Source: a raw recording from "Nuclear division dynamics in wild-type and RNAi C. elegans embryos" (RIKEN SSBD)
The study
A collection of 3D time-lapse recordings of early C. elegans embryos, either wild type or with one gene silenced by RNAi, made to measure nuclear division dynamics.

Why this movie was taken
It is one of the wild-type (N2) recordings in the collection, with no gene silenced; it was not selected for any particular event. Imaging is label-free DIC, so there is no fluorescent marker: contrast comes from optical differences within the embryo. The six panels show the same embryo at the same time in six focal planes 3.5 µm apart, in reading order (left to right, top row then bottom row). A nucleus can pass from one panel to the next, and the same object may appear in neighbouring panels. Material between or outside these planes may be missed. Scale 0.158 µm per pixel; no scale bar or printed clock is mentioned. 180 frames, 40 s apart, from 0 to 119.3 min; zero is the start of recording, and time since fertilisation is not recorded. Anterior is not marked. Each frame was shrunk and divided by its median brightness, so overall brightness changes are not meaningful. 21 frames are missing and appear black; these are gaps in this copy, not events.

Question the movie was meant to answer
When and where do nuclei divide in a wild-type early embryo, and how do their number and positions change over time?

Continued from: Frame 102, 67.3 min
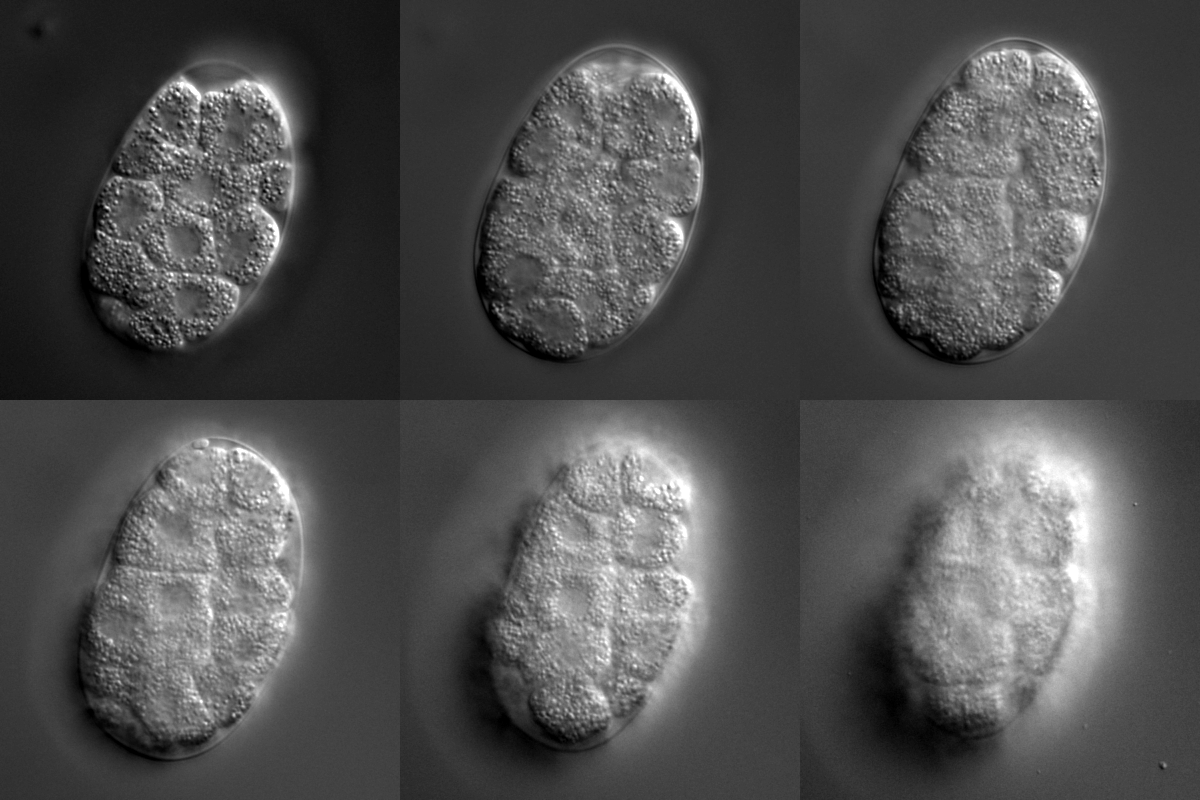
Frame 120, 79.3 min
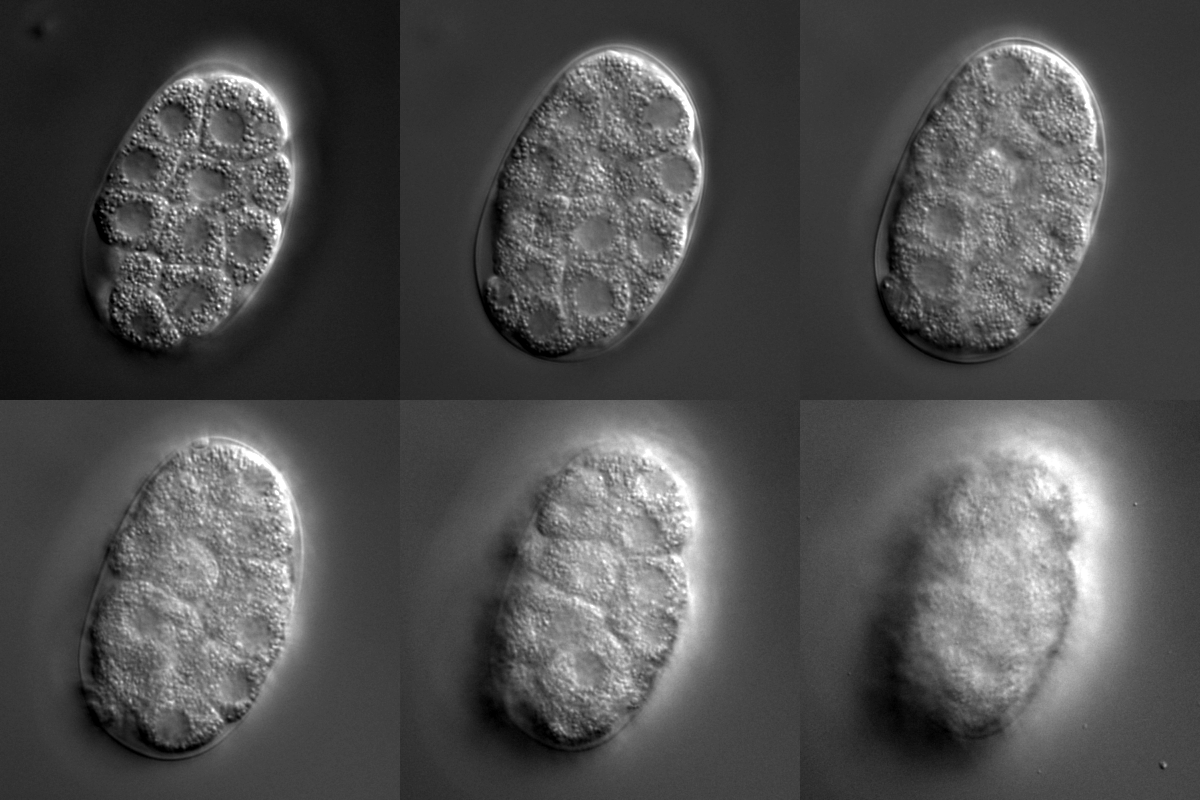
The AB lineage has left its fourth mitosis and returned to interphase, while mitosis has passed to the MS daughters. Round AB nuclei reappear across the first planes between about 69 and 72 min and are large and crisp by 79.3 min, supporting completion of most or all of the wave, though sixteen cannot be counted securely.

P3's two daughters were separate by 68.0 min, and their nuclei formed by about 69 to 70 min. The posterior one is presumptive D and the smaller ventral one presumptive P4, the germline precursor.

Both presumptive MS daughters kept round nuclei to about 75 min and lost them by 76.7 min, roughly 22 min after MS's breakdown. By 78 min boundaries in the fifth plane had shifted from upright to oblique, so division is probably under way or done, taking the embryo toward 26 cells, but sisters cannot be matched.

A gap has opened at the posterior–ventral shell, and two large nuclei, presumptive Ea and Ep, lie inward of that flank in the third plane; Ea's has moved about 2 µm farther from the shell since 72 min. This could be early gastrulation, which in other embryos begins near the 26-cell stage and depends on apical myosin (PMC3583717), but local retraction would look similar.

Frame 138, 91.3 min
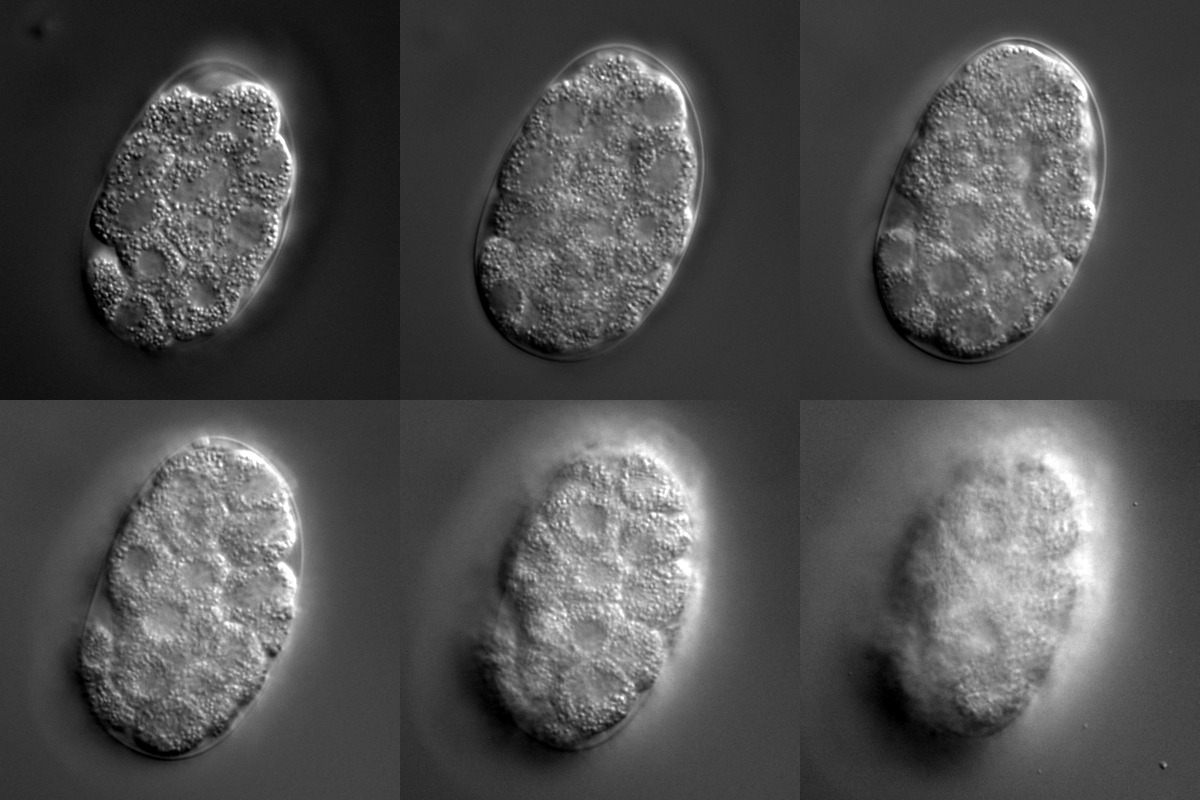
The embryo has probably reached about 28 cells, and the AB lineage is now entering its fifth division. AB nuclei stayed crisp through about 89.3 min, but by 91.3 min several in the first plane are broad, ill-defined clear zones, and the anterior cells have pulled back from the shell with deeper dorsal notches, as in prophase rounding. The roughly 26 min since the last AB breakdown is much longer than the earlier 13 to 17 min intervals. Some deeper nuclei remain round, so not every cell is in step.

Presumptive Ca and Cp divided first. They rounded up by 83.3 min and lost their nuclei by about 84 to 85 min, and smaller posterior cells with distinct nuclei followed by 87.3 min. Nuclei had also reappeared in the central region by about 89 min, suggesting that the MS daughters finished dividing.

Presumptive Ea and Ep still hold nuclei in the third plane, Ea's having moved from about 9 to about 13 µm from the ventral shell since 80 min. A posterior–ventral cell, probably a P3 descendant, now bulges to the shell where the gap was, leaving a notch ahead of it. This strengthens the case for gastrulation, where apical myosin and neighbour spreading probably cooperate, though cell identities remain uncertain.

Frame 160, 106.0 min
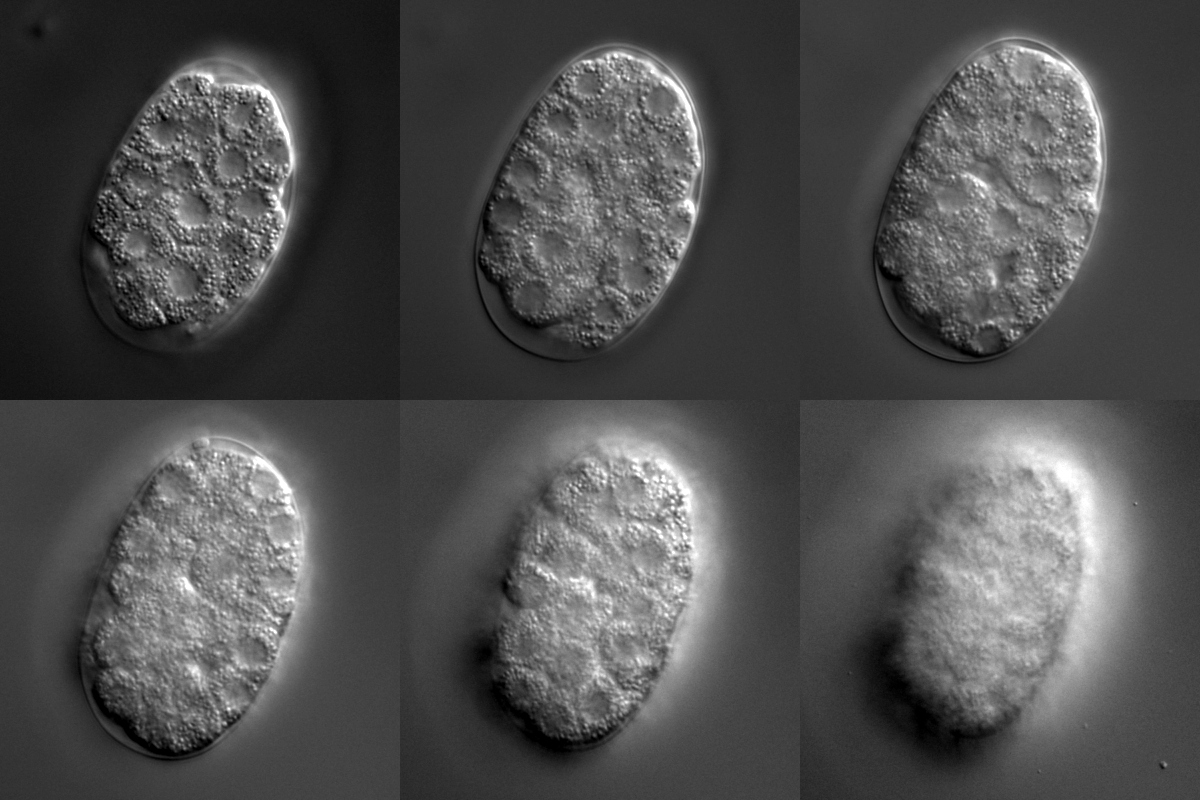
The AB lineage has completed most or all of its fifth division, and mitosis has passed to the presumptive gut precursors. The notches between anterior and dorsal AB cells multiplied by 94.0 min, and these cells became smaller profiles by 96.0 min. Their nuclei were small and distinct by about 98.6 min and remain crisp now, so the lineage is back in interphase. If all sixteen divided, the embryo had about 44 cells before the gut precursors' division, too many to count securely.

Presumptive Ea and Ep, inside the embryo, entered mitosis one after the other. Ea's large nucleus in the third plane was sharp at 96.6 min but lost by about 98.6 min, while Ep's stayed round until about 100 min and was gone by about 102 min. Curved new boundaries then appeared, with smaller nuclei from about 104.6 min, suggesting division toward four E cells. In other embryos, the E lineage pauses its cycle and divides after ingressing; this timing fits.

The posterior cells have drawn away from the shell since about 98.6 min, probably through rounding or compaction. Bright clefts inside deeper planes may be intercellular spaces, perhaps opened by gastrulation movements.

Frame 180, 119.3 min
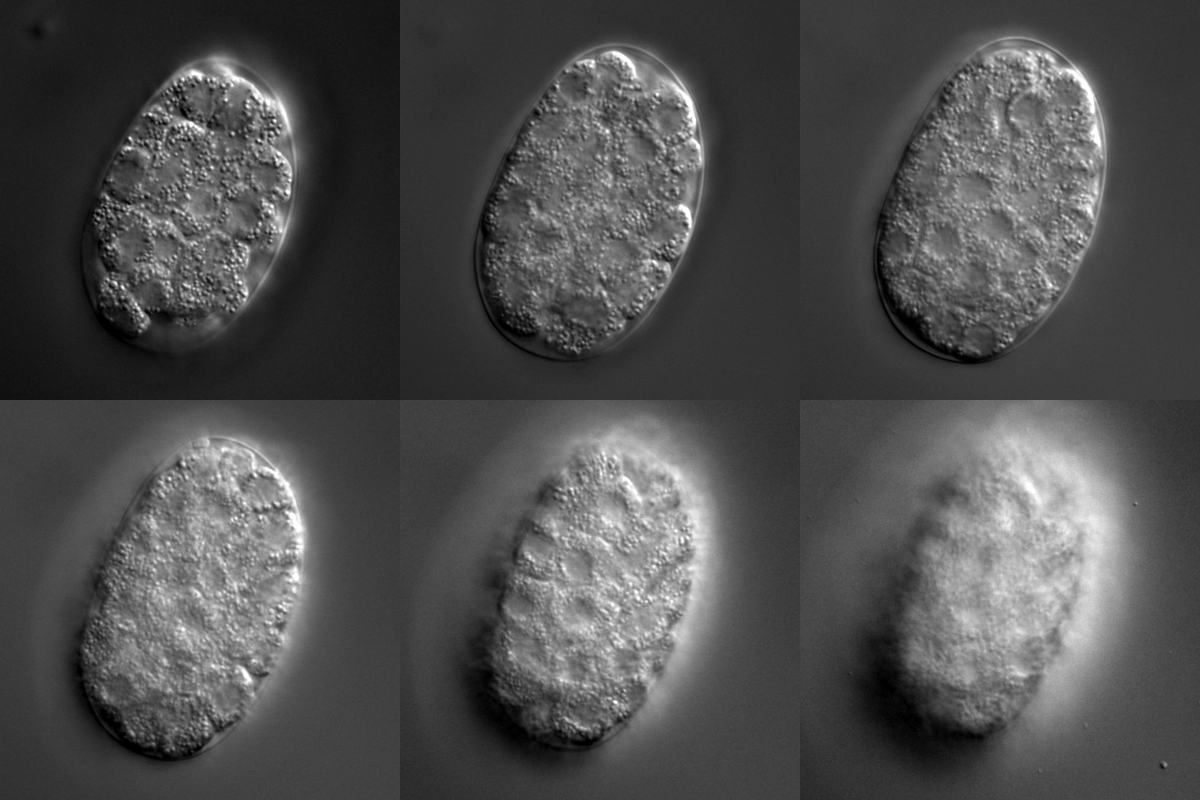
The embryo is ending the recording as its AB lineage enters a sixth round of division, this time less in step. Most AB nuclei stayed large and crisp through 114.6 min. Several in the first plane had softened by 117.3 min, and by 119.3 min broad granule-poor zones and a new anterior cleft mark probable spindles and early cleavage, while other nuclei remain round. The AB interval is now roughly 26 min, close to the last one. In other embryos, later cycles lengthen mainly through longer S phases.

A posterior cell, probably a C descendant, led this wave: its large first-plane nucleus was lost by 114.6 min, and a smaller one lay there by 117.3 min, with a separate lobe behind it by then.

Interior nuclei remain visible in the third and fifth planes, consistent with E daughters in interphase, though lineages cannot be assigned. The deep clefts had closed by 108.0 min, so they were probably transient gaps during division or rearrangement rather than lasting gastrulation spaces.

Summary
The early embryo divides a fixed volume of cytoplasm without growing, using polarity, lineage-specific timing and eggshell confinement to place its cells. The pronuclei, joined at 0 min, centred and rotated. The zygote then cleaved unequally by 8.0 min into AB and P1, as expected from PAR-biased spindle pulling. AB entered mitosis at about 17 min and P1 at about 20 min, giving four cells by about 23 min. ABp's displacement beside P1 set up the dorsal side.

ABa and ABp divided at 31–34 min with a strong left–right skew, probably driven by chiral cortical flow. EMS followed at about 36 min and P2 at about 39 min, making eight cells by 42–44 min. Further AB rounds began near 47, 64, 91 and 117 min, with other lineages dividing between them; P3, the germline cell, divided at about 66–68 min. Presumptive gut precursors moved inward by 79–91 min and probably divided at about 98–106 min, Ea first. Fate signalling and molecular forces were not visible.

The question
This movie answers the question partly: clearly to about 15 cells, and less securely afterwards. Nuclei increased from two joined pronuclei (0.0 min) to two daughter nuclei (10.0), four (27.3), eight (44.7), twelve (54.7) and probably fifteen (64.6). AB cells divided in near-synchronous waves, while EMS, P2 and their descendants divided at staggered times. Nuclei spread across the embryo's length and depth, with obvious shifts during the AB skew (32.7–34.0), ABpl's ventral–anterior migration (38.0–44.7) and presumptive Ea's inward movement of about 6 µm (72–92). Later totals of about 24, 26, 28 and 44 are inferred from lineage waves. Missing frames, 3.5 µm spacing and poor contrast in deep planes prevent complete counts and sister assignment.

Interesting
1. The AB interval rose from about 13–14, 15–16 and 17 min to roughly 26 min in the last two rounds, a step rather than a steady drift. A longer S phase, perhaps from falling replication factors, could explain this; in two- and four-cell embryos SLD-2 and SLD-3 levels vary inversely with S-phase length (PMC7771872). I am fairly confident of the lengthening but not its cause. Fluorescent PCNA and histone imaging, with checkpoint depletion, would test it.

2. ABa and ABp bulged into EMS at about 29.3 min, before their nuclear envelopes broke down. AB cells may become tenser before mitosis, or EMS may spread actively. The shape change is clear; the mechanism is uncertain. Myosin and membrane imaging with laser cuts of each cortex would separate these.

3. The presumptive E daughters kept nuclei from about 60 min to about 97 min (Ea) and 100 min (Ep) while appearing to internalise. Delayed mitosis may help ingression by preserving apical myosin contraction. I am moderately confident, since identities were inferred. An END-3 or ELT-2 reporter with lineage tracing would confirm them, and forcing earlier E division would test the dependence.

